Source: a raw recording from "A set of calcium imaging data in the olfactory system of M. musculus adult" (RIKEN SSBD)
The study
In vivo two-photon GCaMP imaging (Olympus FV1000) of the adult mouse olfactory system, from sensory neurons in the epithelium to their axon terminals in olfactory bulb glomeruli and to mitral/tufted cells. Activity is compared during nasal airflow and during odors at several dilutions.

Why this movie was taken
It is one of several repeat trials at different airflow rates in one field (anterior1); this is rate 100 (probably mL/min), trial 2. GCaMP (variant not recorded) reports calcium in olfactory sensory neuron axon terminals in glomeruli. Both panels show the same 509 x 509 µm field, 1.99 µm per pixel. Left: fluorescence, gray, fixed contrast, lightly smoothed. Right: dF/F against the mean of 0-9 s, blurred by 4 µm: black no change, red +12%, yellow +32%, white +60% or more, blue -10%, cyan -20%. There are 104 frames, 0.429 s apart, as a 3-frame running mean, from 0.0 to 44.2 s. Stimulus times are not recorded; onset near 13 s is only inferred from sampled trials of this series, and the end is unknown. Motion and bleaching are uncorrected and detector offset is not subtracted. The scan is too slow to resolve sniffs; fast flicker or banding may be aliasing.

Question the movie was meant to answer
Does calcium in these axon terminals change during nasal airflow and, if so, where and when?

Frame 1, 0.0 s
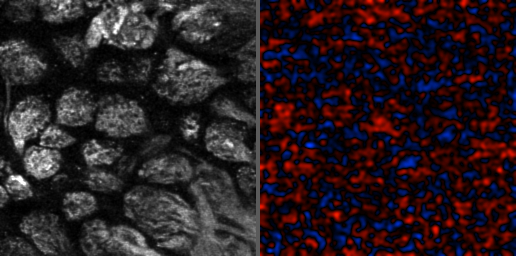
Olfactory sensory neuron axons end here in glomeruli, the rounded, GCaMP-filled islands of neuropil roughly 50-130 µm across. Streaky bundles at one corner of the field are probably incoming axons of the olfactory nerve layer. The dark gaps are tissue without the reporter, probably holding periglomerular cells, glia and vessels.

From other work, each glomerulus collects axons from neurons expressing the same odorant receptor, so each acts as one input channel. Spikes arriving from the nose open presynaptic calcium channels, and the calcium entry drives glutamate release onto mitral/tufted and local cells. GCaMP reports that calcium, so it tracks input to the bulb rather than the bulb's output. Many of these sensory neurons are also known to respond to air pressure through their cAMP pathway, so airflow alone might excite some glomeruli and spare others. That is the question here.

For now the terminals appear to be at rest. Resting fluorescence outlines the glomeruli, but its brightness also depends on expression and focus, so bright glomeruli are not necessarily active ones. The dF/F map is mostly fine positive and negative speckle that ignores glomerular borders. Weak rises over two or three glomeruli could be slight spontaneous activity or noise, and this frame belongs to the baseline period itself.

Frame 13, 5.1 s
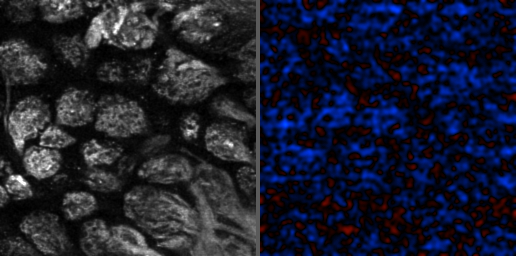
The sensory terminals still show no clear, glomerulus-specific response. Instead, GCaMP fluorescence drifts slightly across the whole field, a little above the baseline mean around 1-3 s, then below it by 4-5 s. The swing is only about 3-4% either side of the mean in glomeruli and slightly larger in the gaps, and it runs through glomeruli, nerve bundles and gaps alike, partly in horizontal bands. Channels fed by different odorant receptors would hardly be expected to shift together with the unlabelled tissue, so a slow change in focus, blood absorption or excitation, or aliased breathing, is more likely than altered spiking. A small common fall in spontaneous terminal calcium cannot be excluded.

One small glomerulus in the lower part of the field rises weakly near 1.7 s and fades by about 3.4 s. This may be brief spontaneous input, but it barely exceeds the noise. The glomeruli keep their outlines and positions, so gross movement is not evident. These weak fluctuations set the floor that an airflow response must exceed.

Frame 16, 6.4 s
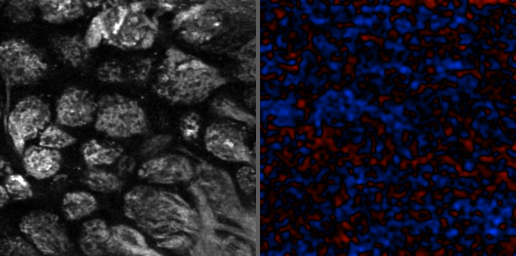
The sensory terminals remain at rest, and the field-wide dip is easing: by 6.4 s GCaMP fluorescence is back near the baseline mean over much of the field, in nerve bundles and unlabelled gaps as well as glomeruli. This recovery within about a second fits the earlier reading of a shared optical or physiological fluctuation, such as slight focus or blood-volume change, better than altered input from many receptor types.

One round glomerulus left of the field's centre, in the upper half of a horizontal low band, is about 7% low until 6.0 s, and the deficit approximately follows its outline, easing to about 4% by 6.4 s. Its terminals may carry slightly less spontaneous calcium now than at other times in the 0-9 s reference period. However, the band crosses neighbouring glomeruli and gaps, and the deficit eases together with them, so banding is the stronger explanation. The weak rise just below that band also ignores glomerular borders, so no channel shows convincing excitation.

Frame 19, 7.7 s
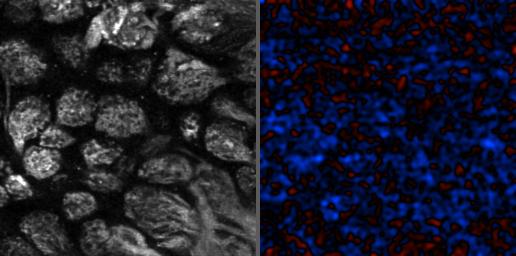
The sensory terminals still show no sustained, glomerulus-specific change. The low signal in the round glomerulus left of centre breaks up between 6.9 and 7.3 s and no longer follows its outline, which weakens the earlier suggestion that its spontaneous calcium was reduced. The tissue just below it, slightly raised at 6.4 s, is slightly below baseline by 7.7 s.

That new dip is only about 3-5% and runs as a broad horizontal zone through the middle of the field, crossing glomeruli, unlabelled gaps and nerve bundles, while the upper and lower edges stay mixed or slightly raised. Two small glomeruli within or just below this zone look a little lower than their surroundings, but only briefly. Low and high zones that shift position within about a second fit slow scanning across a breathing or pulse rhythm better than changing receptor input, though this cannot be proved here. The glomeruli keep their shapes and resting brightness, so the terminals are probably still in their pre-stimulus state.

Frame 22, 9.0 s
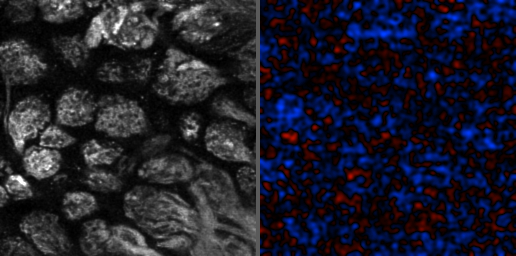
The sensory terminals show no sustained excitation as the 0-9 s reference period closes, and the broad mid-field dip in GCaMP signal has largely broken up by 9.0 s. It fades across glomeruli and unlabelled gaps together, which again favours a shared optical or breathing-related fluctuation over receptor input.

Two glomeruli stand out slightly. A small round one in the lower left averages about 4% low at 7.7-8.6 s, approximately within its outline, then recovers by 9.0 s. The upper part of a larger glomerulus near the left edge is low from 8.2 s, with a loss of about 5-6% averaged over the glomerulus, while a small spot at its lower border rises at 8.6-9.0 s. A slight fall in spontaneous terminal calcium could explain either dip, but the low-high pair in the larger glomerulus would also fit a small tissue shift. Both changes remain close to the noise, so resting input probably continues without a recognisable airflow response.

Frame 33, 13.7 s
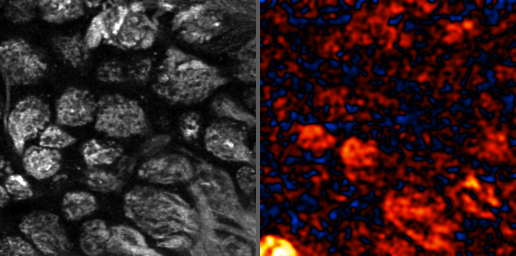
The sensory terminals now receive a burst of input, and it is selective for particular glomeruli. Nothing exceeds the earlier fluctuations through 12.9 s, yet by 13.7 s calcium has risen in several glomeruli, an onset within about a second that fits the inferred airflow start near 13 s.

The glomerulus cut off by the lower left corner responds first and most, up about 36% at 13.3 s and 85% at 13.7 s. Two small glomeruli left of centre and the large striated one near the bottom rise roughly 13-20%, as does part of the fibre-rich tissue beside it, perhaps because spikes also raise calcium in incoming axons. The small glomerulus beneath the striated one also gains about 20%. Other glomeruli rise weakly, while several lower-left neighbours of the strongest responder stay near baseline.

Because these rises follow glomerular outlines, unlike the earlier bands, spike-driven presynaptic calcium entry is the likely cause. Receptor types probably differ in sensitivity to air pressure, though trace odour in the air could give the same pattern.

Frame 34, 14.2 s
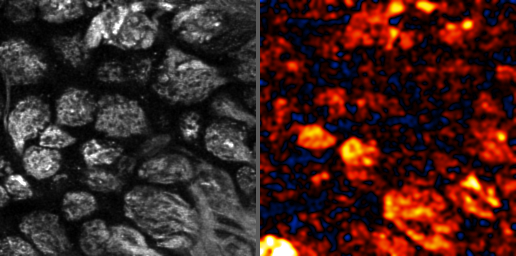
The sensory terminals in the responding glomeruli keep gaining calcium, and the response grows mainly by strengthening within the same channels. The corner glomerulus reaches about 125% on average, the two small ones left of centre about 33%, the large striated one about 20% and the small glomerulus beneath it about 30%. Continued firing probably adds calcium faster than the terminals clear it, although GCaMP kinetics and the running average also stretch the apparent rise.

Selectivity persists: the round glomerulus just below the leftmost of the two small responders stays near baseline, as does the large one just above the other. This argues against a shared focus or blood change.

Within the fibre-rich tissue, separate strands and a wedge-shaped patch rise clearly, while gaps between them do not. Active axons probably run here beside quiet ones. Foci at the upper edge also climb past 40%, and weaker ones strengthen near the right edge, perhaps where responsive terminals cluster.

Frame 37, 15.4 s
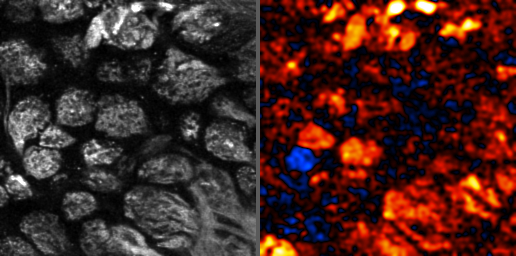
The sensory input now diverges between channels: some glomeruli pass their peak, others keep gaining calcium, and one falls below rest. The corner glomerulus, the two small ones left of centre, the large striated one and the small one beneath it peak around 14.2-14.6 s and then weaken. By 15.4 s the small pair drops from about 40% to 23-28%, and the corner halves to about 60%. Receptor adaptation or presynaptic inhibition by local interneurons could reduce calcium entry, though the airflow may also have changed. Meanwhile two foci at the upper edge climb to about 75-80% and hold, so their axons probably recruit later or adapt more slowly.

The round glomerulus beneath the leftmost small responder, near baseline at 14.2 s, falls to about -7 to -9% by 15.0-15.4 s. Unlike the earlier dips, this fills its outline and lies beside a still-elevated neighbour, so a shared blood or focus change is unlikely. Its terminals have probably lost tonic calcium, through reduced spontaneous firing or presynaptic inhibition; this movie cannot tell which.

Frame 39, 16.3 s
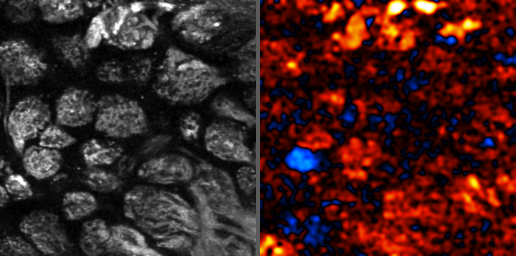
The glomeruli now separate further into transient, sustained and suppressed channels. Calcium keeps draining from the early responders: the two small glomeruli left of centre fall to roughly 13-15%, the striated one and the small one beneath it fade similarly, and the corner glomerulus weakens to about 37%. This gradual decline over about a second fits reduced spike-driven calcium entry followed by clearance, with GCaMP decay slowing the apparent fall. The upper-edge foci still exceed 70%, so the airflow has probably not simply stopped; these axons may adapt less.

The round suppressed glomerulus instead deepens to about -14%, still sharply bounded against its weakly elevated neighbour. Suppression that grows as nearby excitation fades could reflect slow presynaptic inhibition, known elsewhere to act through GABA-B receptors, or tonic calcium declining after spontaneous firing drops. Patches of a large glomerulus near the lower left also dip, perhaps a weaker version of the same effect, though its average loss is only about 3% and remains near the noise.

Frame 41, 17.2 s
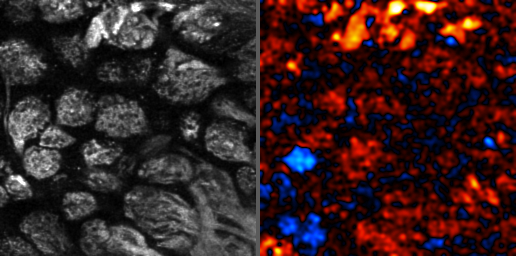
The sensory terminals keep diverging: suppression spreads to more glomeruli as the early excitation fades. The large glomerulus near the lower left drops to about -11% across much of its outline, making a real fall in terminal calcium convincing. The small glomerulus beneath the striated one, about 30% up at 14.2 s, also crosses below rest to about -8%. The small bright glomerulus near the left edge begins to dip, though this is near the noise, and the round one holds near -15%.

The two small early responders left of centre fade further, to about 8-11%, and the corner glomerulus weakens to about 26%. The upper-edge foci still exceed 60% but have begun to decline, whereas the bright strip beneath them stays near 30%.

In other work, presynaptic inhibition of these axons acts largely within a glomerulus (PMC7335155). Such feedback could push the terminals beneath the striated glomerulus below rest after their own burst, as could firing that drops after adaptation in the nose. The round glomerulus showed no clear prior excitation, so there reduced spontaneous firing is probably at least as good an explanation.

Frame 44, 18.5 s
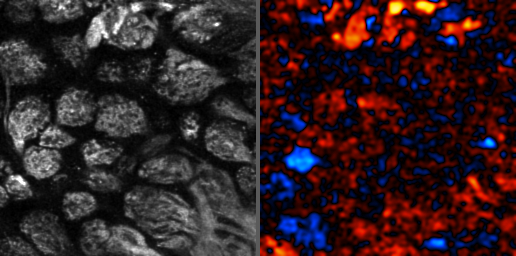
The excitatory input is winding down even in the slower channels, while the suppressed glomeruli stay low. Of the two early responders left of centre, the right one falls from about 11% to 4% by 18.5 s, and the leftmost keeps a weak rise near 8%. The foci at the upper edge drop from about 65% to 50% and the bright strip beneath them from 30% to 22%, so these terminals adapt too, only more slowly, or clear calcium more slowly. The corner glomerulus, by contrast, has almost stopped falling at about 24%, so a small steady input probably follows its initial burst.

The round suppressed glomerulus holds near -14%, the large lower-left one near -9% and the small bright one near the left edge near -4%, while the glomerulus beneath the striated one deepens to about -14%. A loss that outlasts its neighbours' excitation fits a lasting cut in spontaneous firing or slow presynaptic inhibition. A new low patch beside a still-active focus in the upper-right glomerulus could be mixed input, but a slight tissue shift would give the same pair.

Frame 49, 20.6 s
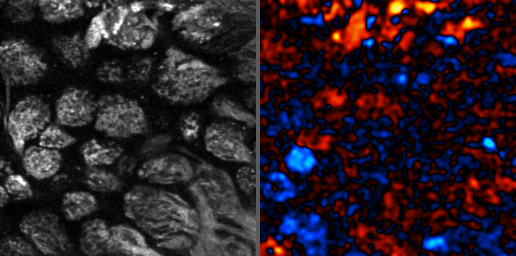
The terminals have settled into a slowly changing state in which a few channels keep low calcium while the remaining excitation declines only gradually. The round suppressed glomerulus holds near -16%, still filling its outline, and the two lower-left ones also stay low. The small glomerulus beneath the striated one keeps sinking, from about -14% to -20%, and is now the most reduced of the glomeruli followed here. Lasting low calcium over two seconds suggests a new, lower level of tonic input, probably from reduced sensory firing or lasting presynaptic inhibition, though a persistent focus shift could contribute. In the small bright glomerulus near the left edge, the loss forms a ring around a near-baseline core; this could mean uneven terminal activity or slight movement.

The corner glomerulus declines only slightly, to about 20%, and the upper-edge foci and the strip below them remain raised. The leftmost small responder keeps roughly 7% beside its suppressed neighbour, little above the fluctuations of the surrounding tissue. The steady plateau in the corner suggests that weak input persists, but whether airflow continues is unknown.

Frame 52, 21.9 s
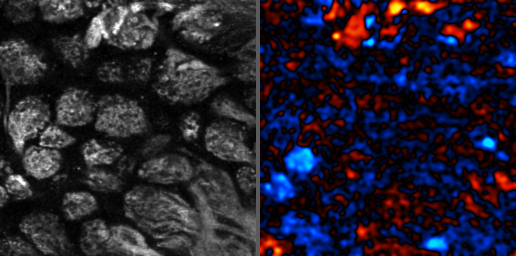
The weak excitation in the middle of the field sinks into a shared dip, while suppression holds. The leftmost small responder falls from about 7% to 1% by 21.9 s, and the upper parts of the round and large glomeruli above it fade too, but glomeruli and gaps alike drop by about 3-4% at the same time. An optical drift therefore explains about half of the responder's fall, and any real loss of input to these terminals is small.

The round suppressed glomerulus reaches about -18% beside its now-quiet neighbour, so its low calcium does not depend on excitation persisting there. The small glomerulus beneath the striated one reaches about -25%. In the small bright glomerulus near the left edge, the loss doubles to about -11% as the near-baseline core drops and the ring fills in, favouring a loss shared by most of its terminals over uneven activity or an edge shift. The corner glomerulus still holds a plateau of about 17% and the upper-edge foci about 40%, so some input, or slow calcium clearance, persists in these channels.

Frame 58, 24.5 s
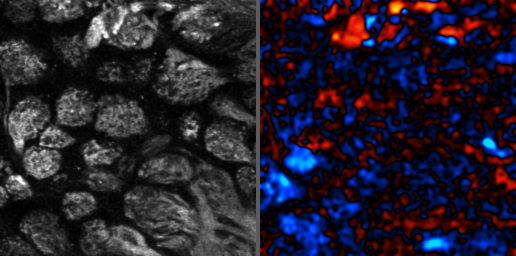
The lasting excitation now ends abruptly. The corner glomerulus holds a plateau of about 18% through 23.2 s, then falls to rest by 24.5 s, and the upper-edge foci, steady near 42% until 23.6-24.0 s, drop to about 31%. Channels that had been nearly level for several seconds lose calcium together, so their common drive has probably stopped. The airflow may have ended near 23.5 s, although no stimulus record confirms it.

The suppressed channels barely change as this happens: the round glomerulus is still near -16%, the small bright one near the left edge and the large lower-left one near -12%, and the one beneath the striated glomerulus near -25%. Slowly returning firing or slowly decaying presynaptic inhibition would allow such a delay.

The large glomerulus near the right edge, which was briefly excited at 14.6 s, is about 12% low, deepest in a focus of about -25% that gains a tail toward its lower end after 23.2 s, perhaps from one subset of axons or a slight shift. The leftmost small responder regains a weak rise from 23.6 s as the faint low zone breaks up, so drift probably exaggerated its disappearance at 21.9 s.

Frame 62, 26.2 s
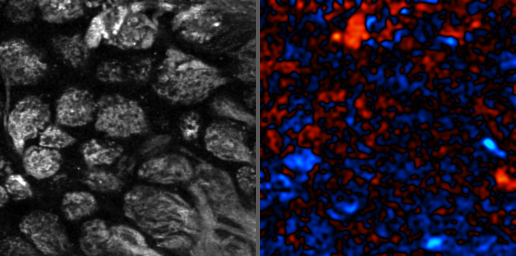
The suppression now lifts, at different speeds in different glomeruli, as terminals in the low channels regain resting calcium. The large lower-left glomerulus recovers from about -12% to -3% by 26.2 s and the small bright one near the left edge from -12% to -5%, its centre first. The round one recovers from -16% to about -10%, while the one beneath the striated glomerulus lags, near -20%. Because this recovery begins within about a second or two of the end of excitation, the same event, perhaps the end of airflow, probably releases both. Spontaneous firing in the nose may be returning, or presynaptic inhibition wearing off.

Excitation at the extreme upper edge runs down to about 10%, slower than the corner, which slips briefly to about -7%. The bright strip beneath the upper edge instead holds at about 20%; persistent input is possible, but a local focus change would also spare it from the common decline. A small glomerulus at the right edge strengthens to about 18%, possibly late input. However, the fixed focal loss just above it, and a low crescent along one border of a small lower-left glomerulus, suggest that slight tissue shift also contributes.

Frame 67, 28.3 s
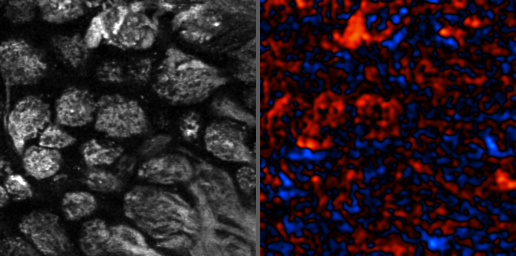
The suppressed channels now regain most of their resting calcium. The round glomerulus, still about 10% low at 26.2 s, recovers from its lower part upward to about -4%, so that by 28.3 s only a narrow low band remains along its upper border. The small bright one near the left edge averages within a few percent of rest but stays partly low. The glomerulus beneath the striated one remains clearly reduced, near -13%. Returning spontaneous firing or waning presynaptic inhibition would explain this recovery, which probably means the cause of suppression is ending, at a rate that differs between channels.

Just above the round glomerulus, the leftmost small responder gains about 20% along its lower border, and from 27.5 s three glomeruli above it rise roughly 4-7%, strongest in their upper parts. Renewed weak input is possible, but the high-low pair at the touching borders and the rim-like rises suggest that slight tissue movement or banding contributes. The focal loss near the right edge and the lower-left crescent weaken too, consistent with terminals recovering or tissue shifting back. The bright strip near the upper edge stays about 20% up, so input or a local focus change persists there.

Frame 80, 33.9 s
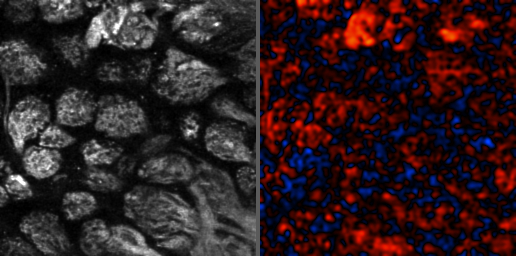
The terminals settle close to rest, and the slowest suppressed channel completes most of its return. The small glomerulus beneath the striated one recovers from about -13% to -2% by 31.8-32.2 s, several seconds after the lower-left ones. In the round suppressed glomerulus the low band thins by 30.0 s and its mean stays within about 3% of rest. Its upper part remains faintly low at 32.2-33.9 s, about -4%, while the surrounding neuropil is about 4% raised. Recovery is therefore nearly complete but lags its neighbours slightly, through somewhat reduced spontaneous firing, lingering presynaptic inhibition, or focus drift.

The high-low pair where the round glomerulus meets the leftmost small responder largely relaxes by 29.2 s, supporting a brief tissue shift. That responder retains a rim-like rise and is more evenly about 7% up by 33.9 s, hinting at weak input, though its neighbours above also brighten slightly.

The strip near the upper edge stays 15-20% up and its rise widens at times within its glomerulus, as do foci in the upper-right one. Persistent spontaneous input or a focus or baseline shift now seems likelier than slow clearance alone. The small glomerulus at the right edge also keeps about 12-18%, with no new strong response.

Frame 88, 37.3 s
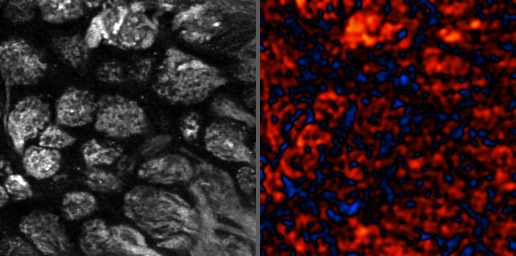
The formerly suppressed channels now sit at their resting calcium. In the round suppressed glomerulus left of centre, the last patchy low signal breaks up by 35.2 s and does not re-form; by 37.3 s the terminals are about 5% above baseline, with a raised rim. This last step is small, however, and by 37.3 s much of the field, gaps included, is also up about 4-6%. Restored spontaneous firing or fully waned presynaptic inhibition would fit, but the shared rise accounts for much of the change.

The leftmost small responder also brightens mainly around its rim, so slight movement may contribute to both.

The large triangular glomerulus at upper right fluctuates around 4-8%, striped at 35.2-35.6 s and fuller at 36.9 s, which suits breathing sampled by a slow scan better than a new response. The focal loss near the right edge fades after 36.0 s. The strip near the upper edge keeps roughly 20%, so its persistent input, focus change or baseline shift continues.

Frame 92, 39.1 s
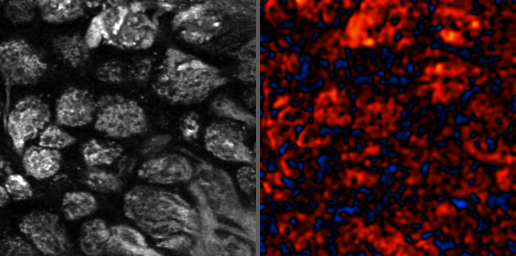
The sensory terminals stay near rest with no new strong input, and the mild late rise persists across much of the field. In the round and large glomeruli above the leftmost small responder, a patchy signal fills in to about 8-10% by 39.1 s, while neuropil in general stays near 6% and the gaps, though patchy, average about 4%. Slightly higher spontaneous firing in those two glomeruli is possible, but a rise shared by most tissue, with only a small excess where GCaMP is rich, suits focus or baseline drift better.

The formerly suppressed round glomerulus remains near baseline inside, so its recovery holds. Its outer left border is raised while the opposite border is low, and the leftmost responder is also brightest along its left and lower rim, a pairing that fits slight sideways tissue movement better than input.

The small glomerulus beneath the right early responder rises about 13% at 38.2-38.6 s and then eases, near the noise. The upper-edge strip stays near 20%.

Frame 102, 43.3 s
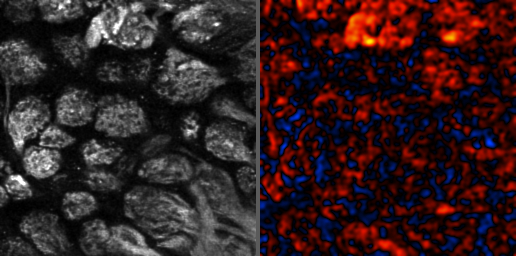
The sensory terminals end the trial close to rest, with neither the early excitation nor the suppression returning. In the round and large glomeruli above the leftmost early responder, the mild late rise falls to about 3% between 39.9 and 43.3 s. It was therefore temporary: a brief increase in spontaneous firing could explain it, but its small size and gradual loss also suit focus drift.

The formerly suppressed round glomerulus stays near baseline inside, so its tonic calcium has probably been restored. A raised rim persists around the leftmost responder until 42.5 s, then thins, as slight tissue movement would produce. A small lower-left glomerulus rises about 5-7% around 41-42 s and falls back, near the noise.

The upper-edge strip holds near 18-19% without a clear trend, as does a focus in the upper-right glomerulus near 16%, while the rest of the strip's glomerulus brightens to about 11%. Since many other glomeruli fall meanwhile, a uniform baseline shift is unlikely; ongoing spontaneous input or a local focus change remains possible.

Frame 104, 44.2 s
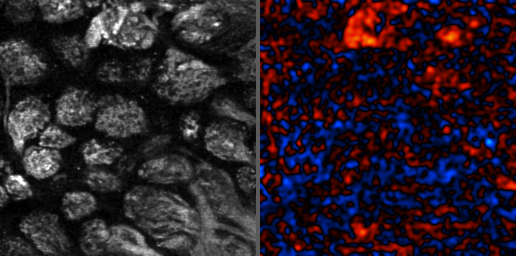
The sensory terminals finish the trial without a new glomerulus-specific response. A weak fall of about 4% spreads through the field by 44.2 s, leaving many glomeruli, gaps and nerve bundles in the middle and lower parts at or a few percent below baseline, in partly horizontal zones. Like the baseline dips, this suits breathing, blood-volume or focus fluctuation better than a loss of input. The formerly suppressed round glomerulus shows only patchy lows, so suppression has not recognisably returned.

The glomerulus containing the upper-edge strip loses much of the weak rise across its right part, while its left part stays roughly 15-20% up and the upper-right focus about 11%. This persistence could be spontaneous input or a local focus change. A small spot near the right-edge glomerulus rises only in the last frame, too briefly to interpret.

Overall, calcium changed selectively from about 13 s: some channels were excited, mostly transiently, some fell below rest after excitation, and others were suppressed directly. Lasting excitation ended near 23.5-24.5 s, and suppression lifted mostly between 24.5 and 32 s. Airflow probably drove this, but without stimulus times or an odour-free control, this movie alone cannot prove it.

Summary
Olfactory sensory neurons send their axons into glomeruli, each known from other work to collect axons expressing one odorant receptor. Spikes admit presynaptic calcium, which drives transmitter release and which GCaMP reports. Until 12.9 s the terminals showed only fluctuations of a few percent, mostly crossing glomeruli and gaps together, probably optical or breathing-related. From 13.3-13.7 s calcium rose selectively: to about 125% in the corner glomerulus, 40% in two small glomeruli left of centre, and 20-30% in a large striated one and a small one beneath it. These peaked near 14.2-14.6 s and then declined, probably as receptors adapted or presynaptic inhibition grew. The corner kept a plateau near 20%, and upper-edge foci peaked later near 80% and faded more slowly. From about 15 s a round glomerulus fell below rest, reaching about -18%; others followed, including the one beneath the striated glomerulus, which swung from +30% to -25%. The lasting excitation ended abruptly at about 23.5-24.5 s, and suppression lifted from about 24.5 s, leaving the round glomerulus within 3% of rest by 30 s and the slowest near rest by 32 s. No comparable second response followed, although one upper-edge strip stayed 15-20% up to the end.

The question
Largely answered for where and when, only partly for cause. Calcium changes in these terminals selectively and in both directions. Frames at 13.7-14.6 s show excitation in the corner glomerulus, the small pair, the striated glomerulus and strands of nearby fibre-rich tissue; 15.4-18.5 s show the slower upper-edge foci. Suppression is clearest at 16.3-24.5 s in the round glomerulus, whose outline it fills beside a neighbour that was excited. Outline-following changes of opposite sign argue against a shared optical cause. Three repeat trials at the same rate give nearly the same onset, sizes, suppression and end, so the changes follow an external event lasting about 10 s. One trial at rate 300 gave stronger, sustained excitation and deeper round suppression (about -30%), which supports dependence on airflow. Stimulus times are still unrecorded and there is no odour-free control, so trace odour or an altered sniff rhythm remain possible. Small late changes are not interpretable, and the upper-edge strip's lasting rise varies between trials, so it may be local focus or tissue shift.

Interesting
1. Suppression took two forms (15-32 s). The round glomerulus fell without clear prior excitation, whereas the one beneath the striated glomerulus fell after its own burst. Airflow may silence spontaneous firing in some receptor types, while adaptation or presynaptic inhibition, reported to act largely within a glomerulus (PMC7335155), may cause the undershoot. I am confident of the losses, which recur in repeats, and unsure of the mechanism. Imaging the same receptor type in the epithelium, and blocking GABA-B receptors in the bulb, would separate these.

2. Channels differed in timing: the small pair fell below 10% within about 5 s, while upper-edge foci still exceeded 70% at 16.3 s and 40% at 23.6 s. In one trial at rate 50, the opening burst was similar in size but the corner's plateau was absent, so the burst may report the onset step, or trace odour, and the plateau the steady flow. I am moderately sure. Repeated steps of filtered air at several flow rates, with sniffing recorded, and loss of the cAMP-gated channel would test this.

3. Activity was uneven within structures: single strands in the fibre-rich tissue (13.7-14.2 s) and foci within upper-edge glomeruli (15-18 s). Active axons may run beside quiet ones, and terminals of one glomerulus may differ in drive. I am fairly sure for strands, unsure for foci, where movement could contribute. Faster, motion-corrected imaging with a calcium-insensitive reference and receptor-tagged axons would help.

